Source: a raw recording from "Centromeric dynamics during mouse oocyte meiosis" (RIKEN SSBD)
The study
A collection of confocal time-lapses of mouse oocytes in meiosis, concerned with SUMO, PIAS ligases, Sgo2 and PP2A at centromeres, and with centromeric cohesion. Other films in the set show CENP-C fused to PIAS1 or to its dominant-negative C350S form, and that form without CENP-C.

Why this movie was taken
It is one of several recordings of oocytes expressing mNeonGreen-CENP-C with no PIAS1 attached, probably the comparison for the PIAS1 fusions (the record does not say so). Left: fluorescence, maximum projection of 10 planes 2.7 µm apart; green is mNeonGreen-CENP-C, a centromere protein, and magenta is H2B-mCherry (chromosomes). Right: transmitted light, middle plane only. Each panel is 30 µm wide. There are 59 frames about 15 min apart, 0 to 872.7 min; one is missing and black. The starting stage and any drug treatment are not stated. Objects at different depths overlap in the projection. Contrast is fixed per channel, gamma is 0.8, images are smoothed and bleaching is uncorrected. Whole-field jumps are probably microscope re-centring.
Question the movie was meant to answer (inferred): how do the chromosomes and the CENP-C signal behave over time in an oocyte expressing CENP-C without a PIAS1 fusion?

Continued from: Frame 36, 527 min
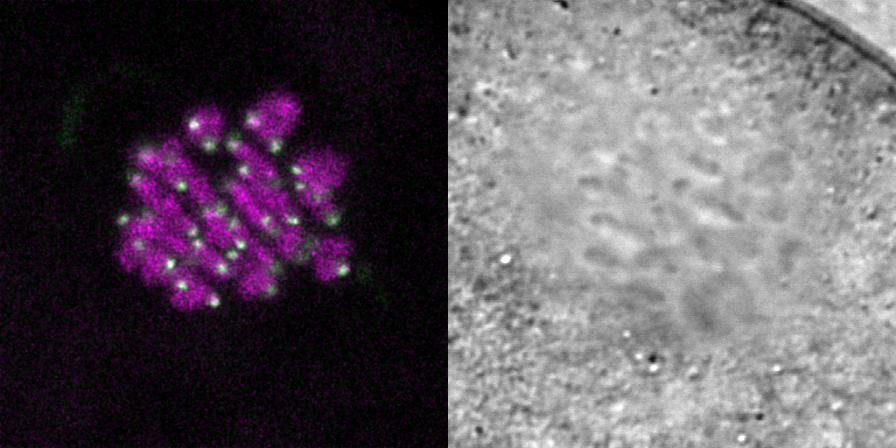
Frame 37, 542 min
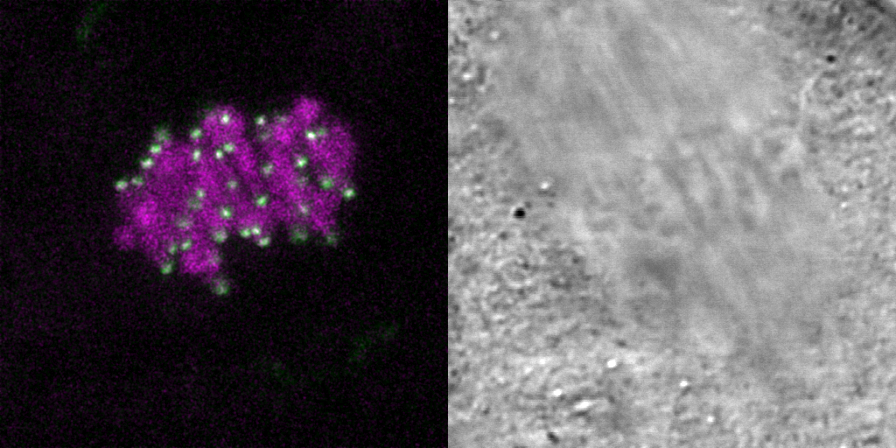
The spindle swings back into view side-on, showing the bivalents in a tighter metaphase I plate than the tilted views of recent frames. Its long fibres reappear in transmitted light, and the diffuse pole-like CENP-C patches now lie about 28 µm apart, against 22-23 µm at 527 min. The axis also turns roughly 20° in projection. A change in tilt best explains this sudden lengthening, although real elongation may contribute. The plate narrowing at the very moment the poles move apart supports tilt, not loosened alignment, as the cause of the broad spread since 451 min.

The bivalents form a slanted band about 16 µm long and locally 8-9 µm deep, and the bodies that stood apart have joined it. CENP-C foci line parts of both pole-facing edges, as expected when homologous kinetochores are pulled in opposite directions. A few foci still extend beyond the band, so alignment is imperfect.

H2B remains continuous between the edges, so homologs have not visibly separated. The nearest cortex is now about 18 µm away, with no migration toward it.

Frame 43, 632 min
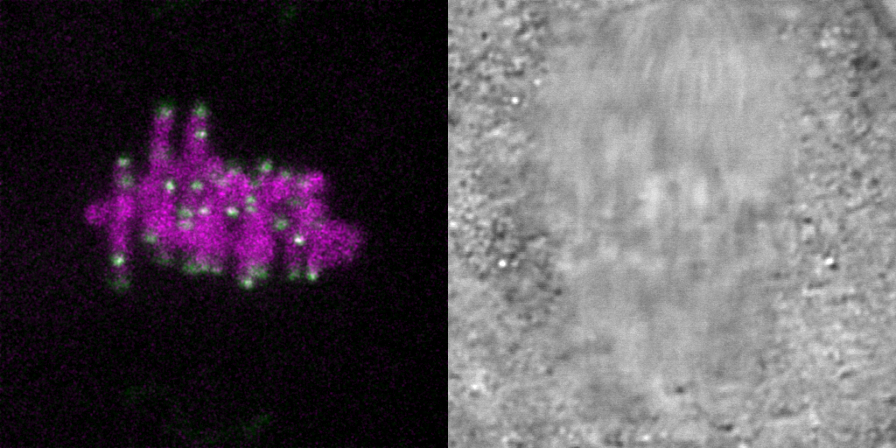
The oocyte holds its homologs under strong opposed pulls in metaphase I while the spindle rotates once more, and anaphase has still not begun. From 542 to 587 min the bivalents lie as slanted parallel rods; by 617 min they and the transmitted-light fibres have swung together by about 30°. One pole-like CENP-C patch reaches the edge of the imaged field by about 602 min, so pole spacing can no longer be read fully, but the long fibres stay visible and the spindle is probably still close to side-on.

CENP-C lines up along one pole-facing edge by 602 min, and the main band is now about 7 µm deep. The other edge becomes ragged from 617 min: two slim chromosome ends project 4 µm toward that pole. At the plate's end, a cross-shaped bivalent carries CENP-C at both tips, the outermost foci about 8 µm apart, the longest stretch yet, with arms protruding sideways at its middle. Chiasmata probably still resist the pull, although weakening arm cohesion could look similar.

Some tips carry two CENP-C foci about 1.5 µm apart along the axis, possibly separating sister centromeres or overlapping bivalents. No sustained migration toward the cortex is visible.

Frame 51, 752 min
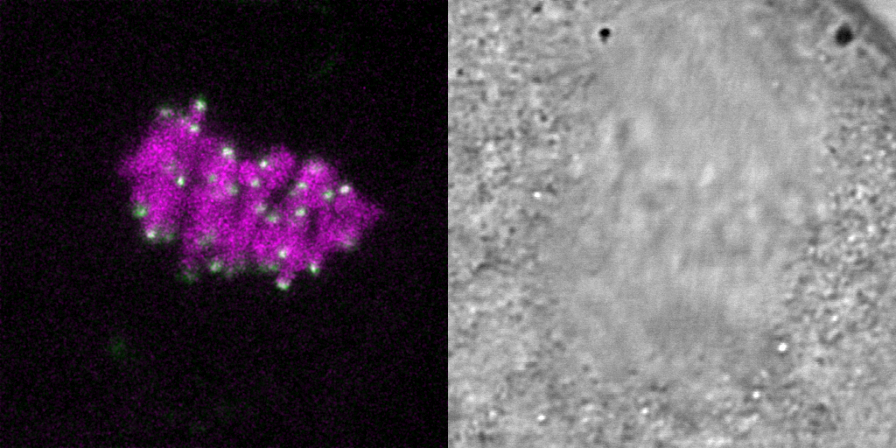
The oocyte remains in metaphase I, now about 12 h after envelope breakdown, with bivalents tugged back and forth but homologs still joined. Slim CENP-C-tipped ends project toward one pole at 632-677 min and toward the opposite pole from 647 min. By 737 min most have drawn in, leaving parallel rods with narrow lanes between them, and at 752 min only short tips protrude. Unequal microtubule pulls probably shift bivalents that stay bioriented.

At the plate's end, a bivalent with sideways arms, probably the cross-shaped one, shortens from about 8 µm between outer foci to roughly 6 µm. That elastic recoil weakens the earlier suggestion of failing arm cohesion. Close CENP-C doublets come and go, so lasting sister splitting is not evident.

The cortex lies about 16-17 µm away from 677 min onward, so migration is not progressing. Anaphase I often comes sooner in other mouse oocytes; checkpoint activity, an unstated treatment or imaging stress could explain a delay.

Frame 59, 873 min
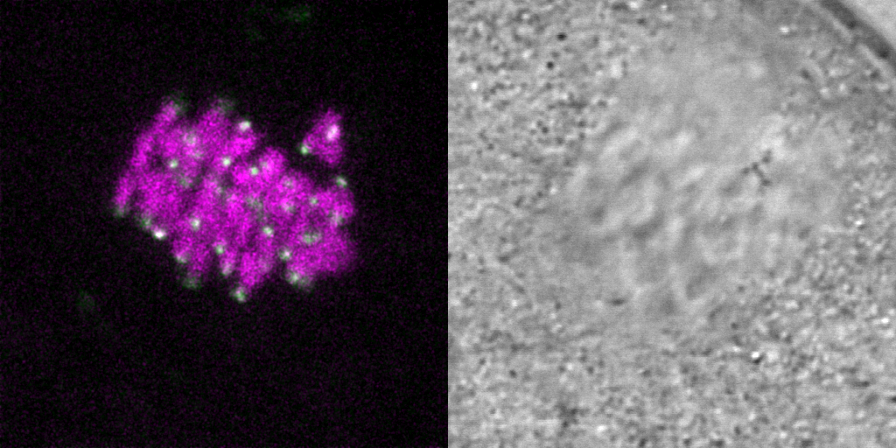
The oocyte ends the movie still in metaphase I, about 14 h after envelope breakdown, with most bivalents under tension and no coordinated homolog separation. At 767 min bivalents form parallel rows along the spindle axis; the chromatin-free lanes then mostly close as the axis rocks by about 20°. At the plate's end, a slim rod with CENP-C at both tips reaches about 8.5 µm at 858 min and remains near 8 µm at 873 min. Its continuous H2B suggests that chiasmata still resist the pull.

Alignment then falters: within the last 15 min a compact body appears off the plate toward one pole. Its two CENP-C foci lie about 2.3 µm apart, turned roughly 25-40° from the spindle axis. This fits a displaced bivalent not pulled straight along the spindle, though a detached homolog with split sisters is possible from one frame.

The cortex stays about 16 µm away, and no polar body forms in view. CENP-C remains punctate at chromosome ends throughout. In a companion oocyte with the same fusion, filmed on the same schedule, homologs have separated by about 8 h, so this delay is not an unavoidable effect of the carrier or the imaging; checkpoint activity, damage to this oocyte or a treatment remain possible.

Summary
The oocyte leaves prophase I arrest at once: by 15 min unbound nuclear CENP-C has leaked away and the nucleolus is shrinking, and by 30 min chromatin is condensing while about seven CENP-C clusters split into many foci, probably as shared chromocentres loosen. By 90 min bivalents form an open arc and many have CENP-C at opposite ends, so microtubules probably pull homologous centromeres apart while chiasmata, held by arm cohesin, resist. A common stretch axis emerges from 105 min and settles by 226 min, with bivalents still scattered along it. Congression is reversible at first, then brings them into a loose metaphase I plate between 286 and 391 min, tightest at 421-436 min. The spindle next swings one way until 466 min and back again, by its own movement or by rolling of the oocyte; tilt makes the plate look looser at 451-527 min. Bivalents keep shifting under tension, but no coordinated homolog separation or polar body appears by 873 min, about 14 h after envelope breakdown.

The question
Partly answered. With CENP-C lacking a PIAS1 fusion, this oocyte condenses its chromosomes, bioriented-looking bivalents appear (90-226 min), and a plate forms (391-436, 542 min). CENP-C changes from clusters and a nuclear haze (0 min) to discrete foci at chromosome ends, nearly 40 at 271 min, as 20 bivalents with mostly fused sister centromeres predict. Foci persist to 873 min, with no lasting sister splitting evident. Homologs stay joined, so this movie cannot show whether centromeric cohesion survives anaphase I. The arrest is not the rule for this construct: of three other CENP-C oocytes, one separated its homologs by 497 min and extruded a polar body, a second had two separated chromosome sets by about 380 min, and a third still held bivalents at 822 min. An oocyte with dominant-negative PIAS1 on CENP-C had separated its chromosomes by about 350 min, and scattered ones followed. What PIAS1 changes needs more oocytes per group.

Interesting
1. Anaphase I never comes, despite a plate by 391 min. Because sister oocytes with the same fusion divide, the carrier alone does not force arrest. The checkpoint may stay active in this oocyte, perhaps through unstable attachments that leave bivalents shifting; damage or an unstated treatment could also block it. The arrest within the recording is clear, its cause unknown. Test: image securin or cyclin B1 and Mad2, add an Mps1 inhibitor, and compare unimaged and uninjected oocytes.

2. Faint CENP-C patches flank the chromosomes, 21-28 µm apart, and turn with the spindle (497 min). A similar band lies on the nuclear edge at 0-15 min and breaks up by 60 min; a sister oocyte shows the same sequence. Acentriolar microtubule-organizing centres behave this way in other mouse oocytes (PMC4501430), so the patches probably mark pole material. Specific CENP-C binding, excess fusion protein and autofluorescence remain open. Test: co-label pericentrin, vary the dose, and image mNeonGreen alone and endogenous CENP-C.

3. The spindle turns without sustained migration to the cortex. After 466 min it and the nearest cortex shift the same way, favouring rolling of the oocyte, whereas the earlier swing was relative to the cortex. Actin-driven positioning may be weak; confidence is low because the view is cropped. Test: image the whole oocyte with actin and cortical landmarks.

